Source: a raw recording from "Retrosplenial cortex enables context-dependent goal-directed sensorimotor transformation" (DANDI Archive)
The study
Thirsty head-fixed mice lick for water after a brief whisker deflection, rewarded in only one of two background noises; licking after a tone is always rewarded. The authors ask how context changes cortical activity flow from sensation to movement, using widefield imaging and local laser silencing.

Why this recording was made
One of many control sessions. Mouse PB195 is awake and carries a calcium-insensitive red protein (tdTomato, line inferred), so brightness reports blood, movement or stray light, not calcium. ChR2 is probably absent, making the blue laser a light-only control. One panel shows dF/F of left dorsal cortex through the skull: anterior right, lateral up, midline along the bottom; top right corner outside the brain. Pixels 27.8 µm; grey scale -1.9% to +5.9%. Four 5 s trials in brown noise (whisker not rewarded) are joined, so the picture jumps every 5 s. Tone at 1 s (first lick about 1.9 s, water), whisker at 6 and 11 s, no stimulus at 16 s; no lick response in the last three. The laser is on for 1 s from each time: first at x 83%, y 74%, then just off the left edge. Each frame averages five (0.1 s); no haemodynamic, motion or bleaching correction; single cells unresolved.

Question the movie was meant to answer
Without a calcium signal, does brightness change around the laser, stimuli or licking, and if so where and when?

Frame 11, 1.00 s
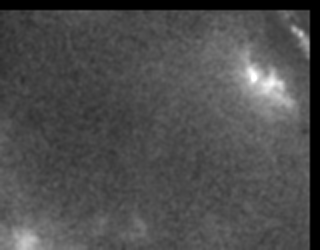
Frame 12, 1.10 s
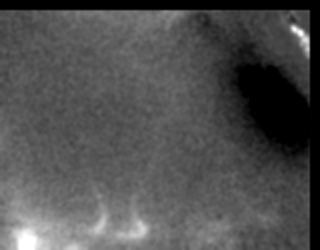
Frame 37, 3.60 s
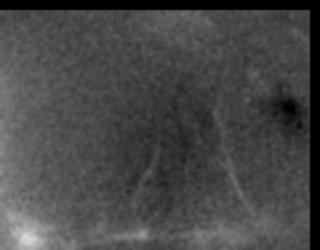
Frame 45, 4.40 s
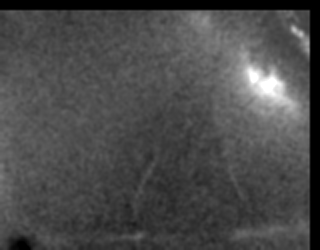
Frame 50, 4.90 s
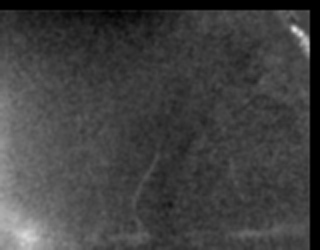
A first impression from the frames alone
The margin flashes and goes dark within a fixed beaded outline, like a structure under thin bone that fills, empties or is pressed, rather than a sliding brain edge. Seen: the bright band has the same knobs and notches in the same places at 0.5, 1.0, 4.4, 6.9, 10.0, 10.9, 11.3, 13.9 and 14.2 s, although its brightness varies greatly. The dark area at 1.1 and 2.2 s has a similarly notched outer border. Established: an edge that slides should move its pattern and usually gives paired bright and dark edges. The frontal bone here borders the orbit, which in mice holds a large venous sinus and a Harderian gland whose porphyrins fluoresce red. Inference: blinks, eye retraction or jaw contraction may fill or press orbital or rhinal venous tissue, changing red light locally. This differs from the notes' shift of the whole brain. A sub-pixel shift across a steep, fixed brightness gradient could also keep one outline, so this is open.

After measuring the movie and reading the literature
Red flicker beside the brain follows face movement
At the front outer edge of the imaged brain, a strip of red light with a repeatable knobbly outline brightens and darkens with behaviour, going dark within 0.3 s of the stimulus in all eight trials that led to licking, possibly because tissue beneath or beside the bone moves with the face.

What is missing comes first: no face video and no raw mean image were available, so the cause is inferred. What is seen is solid. A patch at the front outer edge of the field flashes and goes dark by several percent while the cortex beside it barely changes. The central knob returned in 17 of 17 usable bright frames, other knobs in 8 to 13. The outer border of dark frames mostly lies within a few pixels of the bright one. The knobs are not locked together, since one can act partly alone. Extremes are clipped by the display, so amplitudes are lower bounds.

The reader argued that a fixed outline speaks against a sliding edge. It does not by itself, because a sub-pixel slide over a one-sided edge keeps its outline. Vessels show no horizontal shift in the bright flashes, provided they have about 5% contrast. My vertical test was inconclusive, and axial or local deformation is open.

Darkening is tied to behaviour. In 8 of 8 lick trials from three tdTomato mice it came within 0.1-0.3 s of the stimulus, before the first scored lick; random onsets in the same trials never matched this in 5,000 draws. The paper puts jaw opening near 103 ms in rewarded-context whisker trials. Licking itself is not required. One of 8 no-lick trials also fell, another hit the display floor, and spontaneous dark events occur. Most no-lick trials had no stimulus, so stimulus and lick cannot be separated. A laser-free recording shows the flicker too.

The band appears in all five tdTomato movies and not in the one jRGECO1a movie. One mouse with an offset field is weak evidence, but genotype offers a reason. The red controls are PV-Cre x LSL-tdTomato, and parvalbumin is abundant in fast-twitch muscle. Jaw or orbital muscle may therefore glow red, and its movement past a fixed bone or glue edge would give a sharp knobbly outer border and a blurred inner halo. Venous filling, eye-gland movement, brain movement and glints remain possible.

I found no mention of the band in the passages searched; an unseen supplementary figure of tdTomato controls might show it. The nearest paper I opened already names licking and chewing as causes of brain movement. I read this as a local movement artefact of a known kind. The practical warning is that, in these mice, pixels near this margin can darken from about 0.1 s after a stimulus without a calcium signal. The jaw and pupil traces, the raw image and a look at head-muscle fluorescence would settle it.

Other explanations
Whole-image in-plane shift (0.1). For: a sub-pixel shift across a one-sided edge can keep one outline and one sign. Against a horizontal shift: three vessels show no shift signal in 28 bright frames averaging +4.3% at the margin (contrast% x px: -0.04+/-0.25, -0.23+/-0.31, +0.03+/-0.29); an injected 0.1 px shift at an ASSUMED 5% contrast gives 0.4-0.5. Unfavourable: v3 in dark frames gives 0.485+/-0.353, and the vertical test on the midline was inconclusive (antisymmetric term quiet 0.53+/-0.27, bright -0.05+/-0.54, dark -0.41+/-0.59). Vertical shift is not excluded. A gradient fit on a noise-derived baseline gave R2 0.04-0.07 and the wrong place, but that proxy is unverified.

Axial or non-rigid brain movement against the skull (0.15). For: PMC12119086 names chewing and licking as strong drivers of brain movement. Against: should also appear in jRGECO1a, but only one offset movie was seen.

Orbital or rhinal venous filling (0.1). For: midline and pial vessels brighten in strong dark episodes. Against: margin-midline r is -0.61 over all frames but -0.10 over unclipped frames; the latter drops the strongest events, so this is weak.

Harderian porphyrin or eye retraction (0.1; overlaps tissue movement). Against: natural fluorescence should also show in jRGECO1a mice. No eye trace.

Glint or moving cement reflection (0.1). For: corner glints in dark frames. Against: corner r 0.17 over unclipped frames.

Laser or neural signal: the laser-free movie and the marker speak against both.

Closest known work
PMC12119086 (opened, passages read) is nearest: activity-independent GFP changes with behaviour in mouse cortex through haemodynamic occlusion, and names chewing and licking as strong drivers of brain movement. Same: behaviour-linked change in a control fluorophore. Differs: mainly two-photon within cortex under a window, about 1% changes, no margin band found in the passages read. Left as new: a larger, early, local band at the anterolateral margin in a PV-Cre tdTomato control, with a fixed knobbly border.
PMC3441610 (opened, passages): parvalbumin in rodent fast-twitch muscle; no imaging artefact.
PMC3797395 (opened, keyword search found nothing on muscle): germline recombination in PV-Cre lines.
PMC9590163 and PMC10838283 (abstracts only): off-target cells in PV-Cre brain.
PMC6953699 (abstract only): temporalis movement causes artefacts in human fNIRS.

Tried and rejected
Phase-correlation of the outline (x SD 0.03, y SD 0.76 px): rejected, the crop included the image border. First trial table with a 1 s pre-window gave 0 of 8 early falls without licks; it hid a floor effect and was replaced by a check (1 of 8, plus one that reached the floor). Noise-derived baseline: weak evidence only, since camera offset or processing could also lower corner noise. Margin-midline coupling as proof of venous filling: depends on clipped frames. Matching the outline between mice: not interpretable. Literature searches for an orbital or temporalis artefact in mouse widefield imaging found no match.

